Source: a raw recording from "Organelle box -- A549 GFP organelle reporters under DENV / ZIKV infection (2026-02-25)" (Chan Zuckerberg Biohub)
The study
Live A549 human lung adenocarcinoma cells, each well with one GFP-tagged organelle marker, were imaged in 3D every 6 h on a spinning-disk confocal, in two uninfected wells, one Dengue-infected well and one Zika-infected well per marker.

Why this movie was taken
It is one of 16 uninfected control fields (wells A5 and B5; this is B5) for the GOLGA2 marker, for comparison with nine Dengue and nine Zika fields. Left panel: GFP-GOLGA2 (Golgi apparatus), a maximum projection that may not span the full cell depth, reduced in size, gamma 0.7, fixed contrast; the brightest parts can saturate. Right panel: the same field in label-free phase reconstructed from brightfield, one plane. Only a minority of cells on the plate appear to carry the tag. There is no infection, nuclear or membrane channel. Scale 0.352 µm per pixel. Four frames, at 0, 6, 12 and 18 h after the first; cells can move, divide or detach unseen between them. Bleaching, drift and focus are uncorrected. Fields of one well may overlap. Nobody chose this field for what it shows.

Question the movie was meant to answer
Without virus, what do the GOLGA2 signal and the cells look like over 18 h, and what, if anything, changes?

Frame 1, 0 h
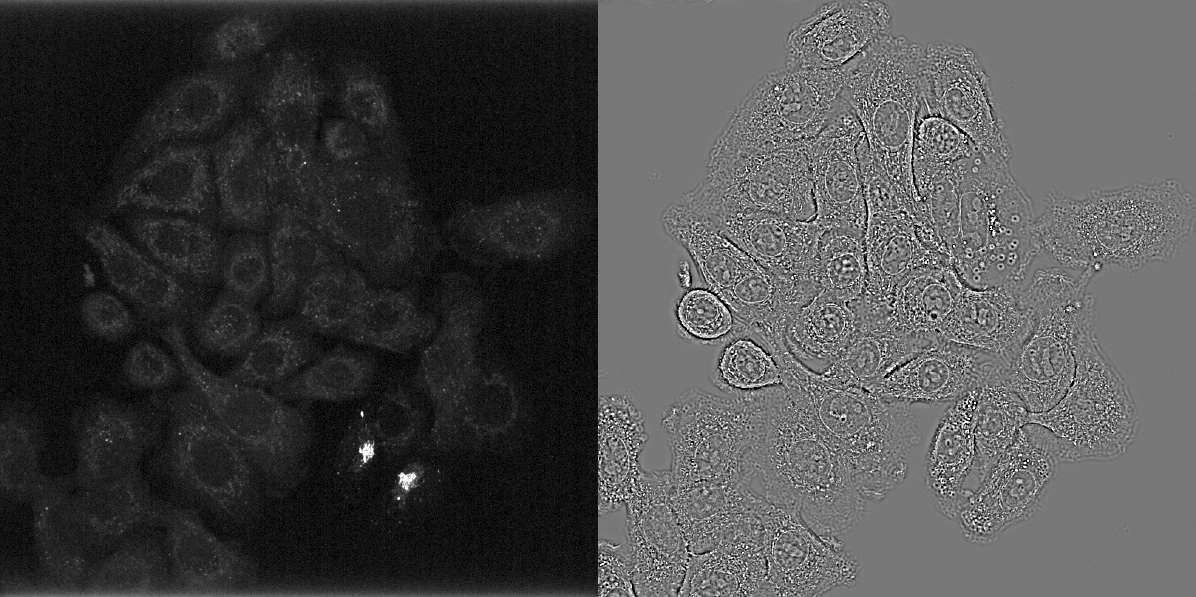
These A549 cells grow as a flat epithelial island, and the tag reports GOLGA2 (GM130), a matrix protein on the cis face of the Golgi. From other work, GM130 helps tether vesicles arriving from the ER and helps link stacks into a ribbon, which dynein and microtubules gather near the centrosome. The ribbon comes apart in mitosis and is rebuilt in the daughters. Flaviviruses remodel ER membranes and mature through the Golgi, and expanded GM130 staining has been reported in Dengue- or Zika-infected Vero and BHK-21 cells (PMC8648732), so this uninfected well shows how much Golgi shape and cell behaviour vary without virus.

At the start, only two cells clearly carry the tag, both in a small three-cell group beside the main island. Each has one compact, lumpy Golgi about 7 µm across next to its nucleus, as expected of an interphase ribbon, plus a few outlying puncta that may be carriers or small separate stacks. Their matching pattern and closeness suggest sisters, but this is a guess. The other cells show only a faint, grainy cytoplasmic glow that spares the nuclei, probably autofluorescence, so their Golgi cannot be judged.

Most cells are spread, with intact nuclei and visible nucleoli. Two at the island's edge are rounded and a third is raised inside it. The edge pair still have nuclear outlines, so they are not in full mitosis; they may be loosely attached or recently divided. One thin, flat region inside the island holds large vesicles or droplets.

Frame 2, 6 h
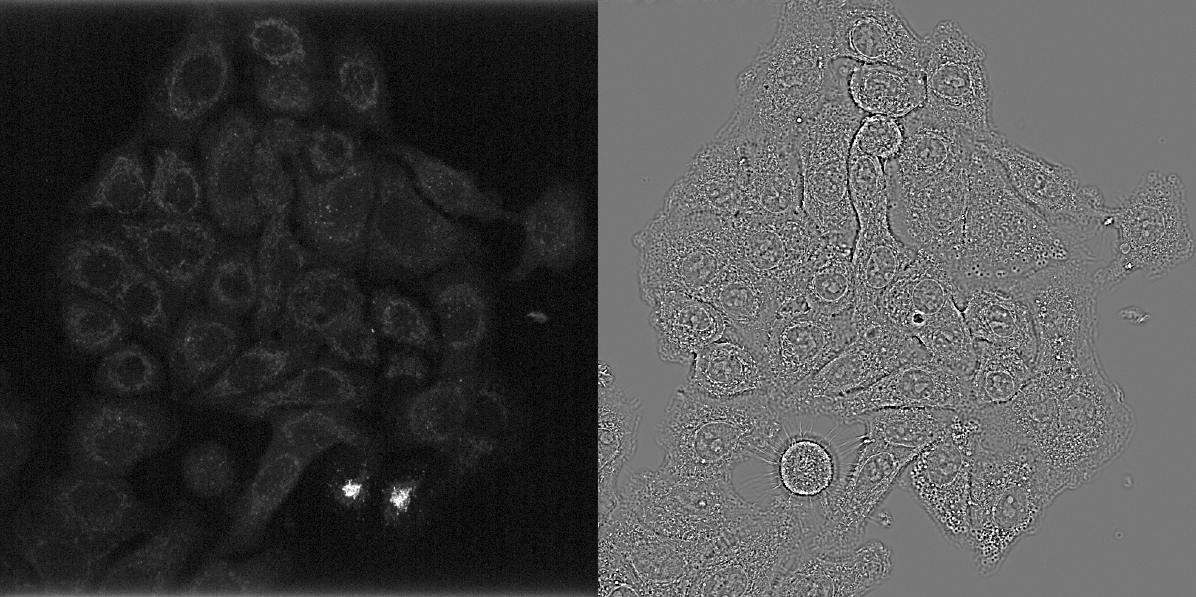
The two tagged cells are still in interphase and each keeps a single compact GM130-bearing Golgi beside its nucleus, with short projections and puncta around it. The ribbon is thus either stable or constantly rebuilt while the cells shift and change shape. The separate bright spot near one Golgi at 0 h is no longer distinct; it may have rejoined the ribbon or left the projection.

Around them the epithelium is spreading and rearranging, and the tagged cells now border neighbours that have moved in. The rounded cells at the island's far edge appear to have flattened into it, which suits reattachment or spreading after division better than imminent division. Deep inside the island, two touching cells of unequal size now stand raised; they may be crowded upward or newly divided.

An untagged cell nearer the tagged pair has become a smooth sphere about 19 µm across, tethered by radiating fibres, and its faint glow no longer spares a nucleus. This is probably mitotic rounding, with retraction fibres and nuclear envelope breakdown, though a detaching cell is not excluded. Without the tag, its expected Golgi dispersal cannot be seen.

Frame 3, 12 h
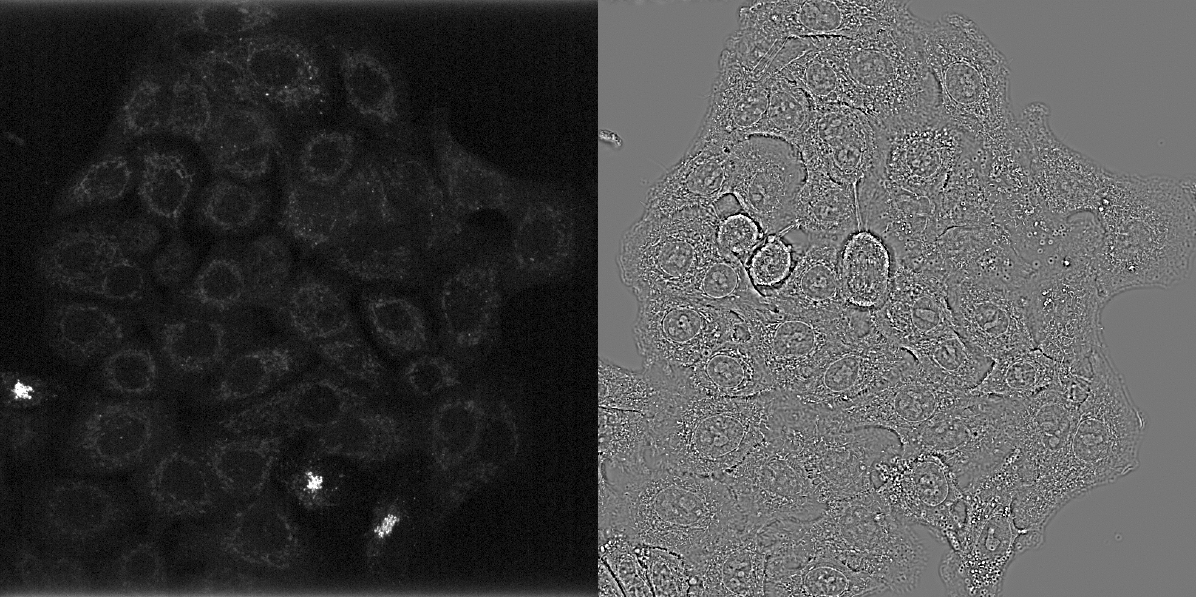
The tagged cells keep compact GM130-bearing ribbons while the untagged epithelium around them divides and spreads. One ribbon keeps its size beside the nucleus, with puncta still around it. The other, in the cell at the island's tip, has drawn out into a beaded bar about 10 by 5 µm, from roughly 8 by 7 µm at 6 h, with fewer puncta nearby. That cell has narrowed, so its Golgi may be following the new shape; loosening of the ribbon before mitosis, known from other cells, is also possible. A third tagged cell at the field's edge, also with a single compact Golgi, has probably moved into view.

The sphere with radiating fibres is gone, and flat cells fill its place, apparently with one extra nucleus. This favours completed mitosis over detachment, but the division itself went unseen. The raised pair of 6 h can no longer be picked out. Elsewhere inside the island, two small, touching round cells look like new daughters, and an oval cell whose faint glow no longer spares a nucleus is probably in mitosis.

Broad lamellae have closed gaps, and the outlying cell has joined the island. Uninfected cells therefore round up often, so rounding alone would not indicate infection.

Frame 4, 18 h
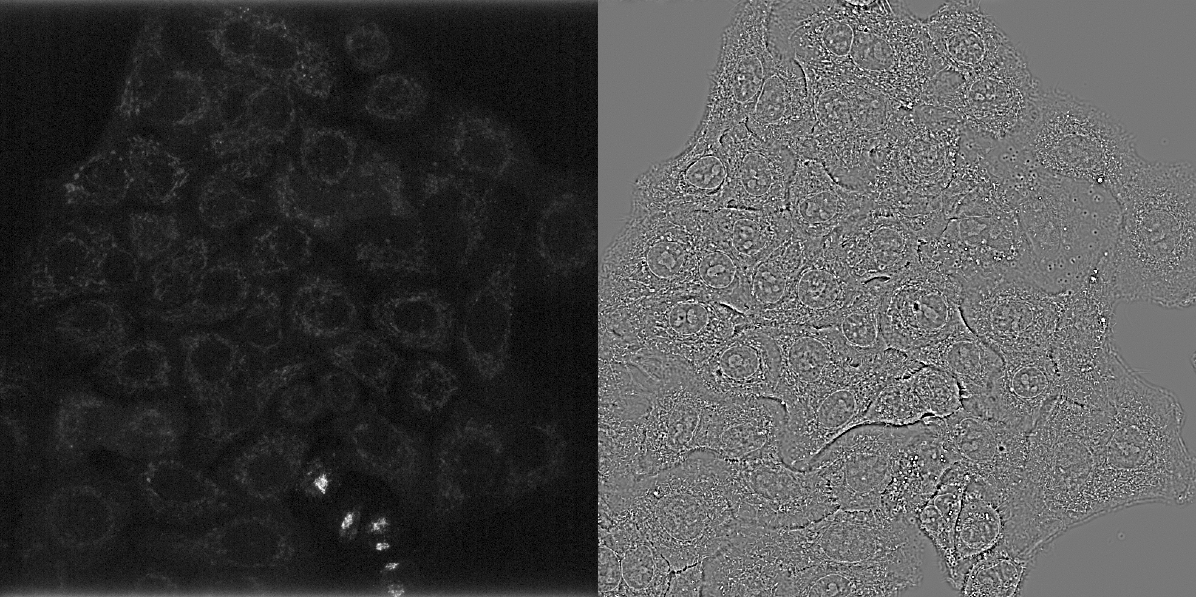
The tagged cell at the island's tip has almost certainly divided, and its daughters are rebuilding their Golgi. Two touching, rounded-up cells replace it, and its single bar gives way to a row of four GM130 clusters, two per cell, about 8 to 10 µm apart within each. In the daughter wholly in view, the cluster facing its sister is the smaller. After mitosis, other cells form a larger Golgi by the centrosome and a smaller one near the midbody, on opposite sides of the nucleus, which later fuse (PMC4679863). The four clusters together hold roughly the GM130 signal of the old bar.

A fifth cluster lies in a narrow cell alongside, across a clear cell border. The other original ribbon is still single and compact but holds only a little over half its 12 h signal, and with the fifth cluster about restores it. The second tagged cell has therefore probably divided too, each daughter already having one ribbon, although a focus change with a tagged cell entering from below is possible. Neither mitosis was seen. The third tagged cell, at the field's edge, has probably moved out of view.

Inside the island, the two round cells and the oval cell have given way to flat, nucleated ones, supporting completed divisions. A raised, tailed body shows two nuclear shadows, so it is probably a newly divided pair. Multiple Golgi clusters can therefore appear without virus.

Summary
These A549 cells form a growing, spreading epithelium, covering about 61% of the field at 0 h and 83% at 18 h, in which interphase cells hold GM130 in a compact Golgi beside the nucleus. In other work, microtubules and dynein keep this ribbon together, and mitosis disassembles it. From 0 to 12 h, two tagged cells each keep one Golgi, about 7 to 10 µm long, while its outline and nearby puncta change, so organisation persists as the cells move and reshape. At 12 h a third tagged cell at the field's edge also has one Golgi; it is gone at 18 h. By 18 h the tip cell has almost certainly divided: two touching rounded cells hold a row of four clusters, two each, the twin-Golgi arrangement known after mitosis (PMC4679863). The other ribbon is still single but holds a little over half its signal, and a cluster in a neighbouring narrow cell makes up most of the rest, so this cell probably divided too. Untagged cells meanwhile round up (6 and 12 h) and are replaced by flat, nucleated cells, as expected of mitosis. Lamellae close gaps and incorporate an outlying cell by 12 h.

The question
Largely answered for these few cells. Without virus, the GOLGA2 signal is a compact, perinuclear Golgi in every clearly tagged cell at 0, 6 and 12 h. At 18 h it is split into paired clusters in the two new cells at the tip and remains single in the others. The cells stay mostly flat, with intact nuclei; they spread, rearrange and divide, without widespread death. Rounded cells and multiple Golgi clusters therefore occur in this control. In another field of the same well, the same four-cluster row appeared at 12 h and each cell had one ribbon at 18 h, so the split state is transient. However, only two or three starting cells inform the Golgi result, no mitosis of a tagged cell was caught, and six-hour gaps leave identities uncertain. Signal totals are approximate because bleaching and focus are uncorrected and the ribbons saturate before 18 h.

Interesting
1. Both tagged cells may have divided within the same six hours, one visibly later in Golgi reassembly than the other. This would suit sisters cycling nearly together. That the tip cell divided is highly likely; that its neighbour did is moderately likely, because focus loss plus a newly arrived tagged cell could give the same totals. Imaging every 5–10 minutes with nuclear and membrane markers would settle the lineage.

2. The faint signal in untagged cells looks slightly more thread-like around nuclei after 0 h, while its average level falls by about a fifth. It could be flavin autofluorescence from mitochondria, or very weak tag expression. Another field of this well shows a smaller rise and two fields of the other uninfected well no lasting one, so focus, spreading or bleaching could explain it. Confidence is low. Untagged parental cells, a mitochondrial dye and full z-stacks would separate these.

3. Vesicles or droplets in the thin, flat region of the island persist in all four frames, but look smaller and more scattered at 18 h than at 0 h. The cell may have consumed lipid or shrunk its vacuoles, but spreading and the single phase plane are alternatives. Confidence is low. Lipid and lysosome dyes with frequent 3D imaging would test this.

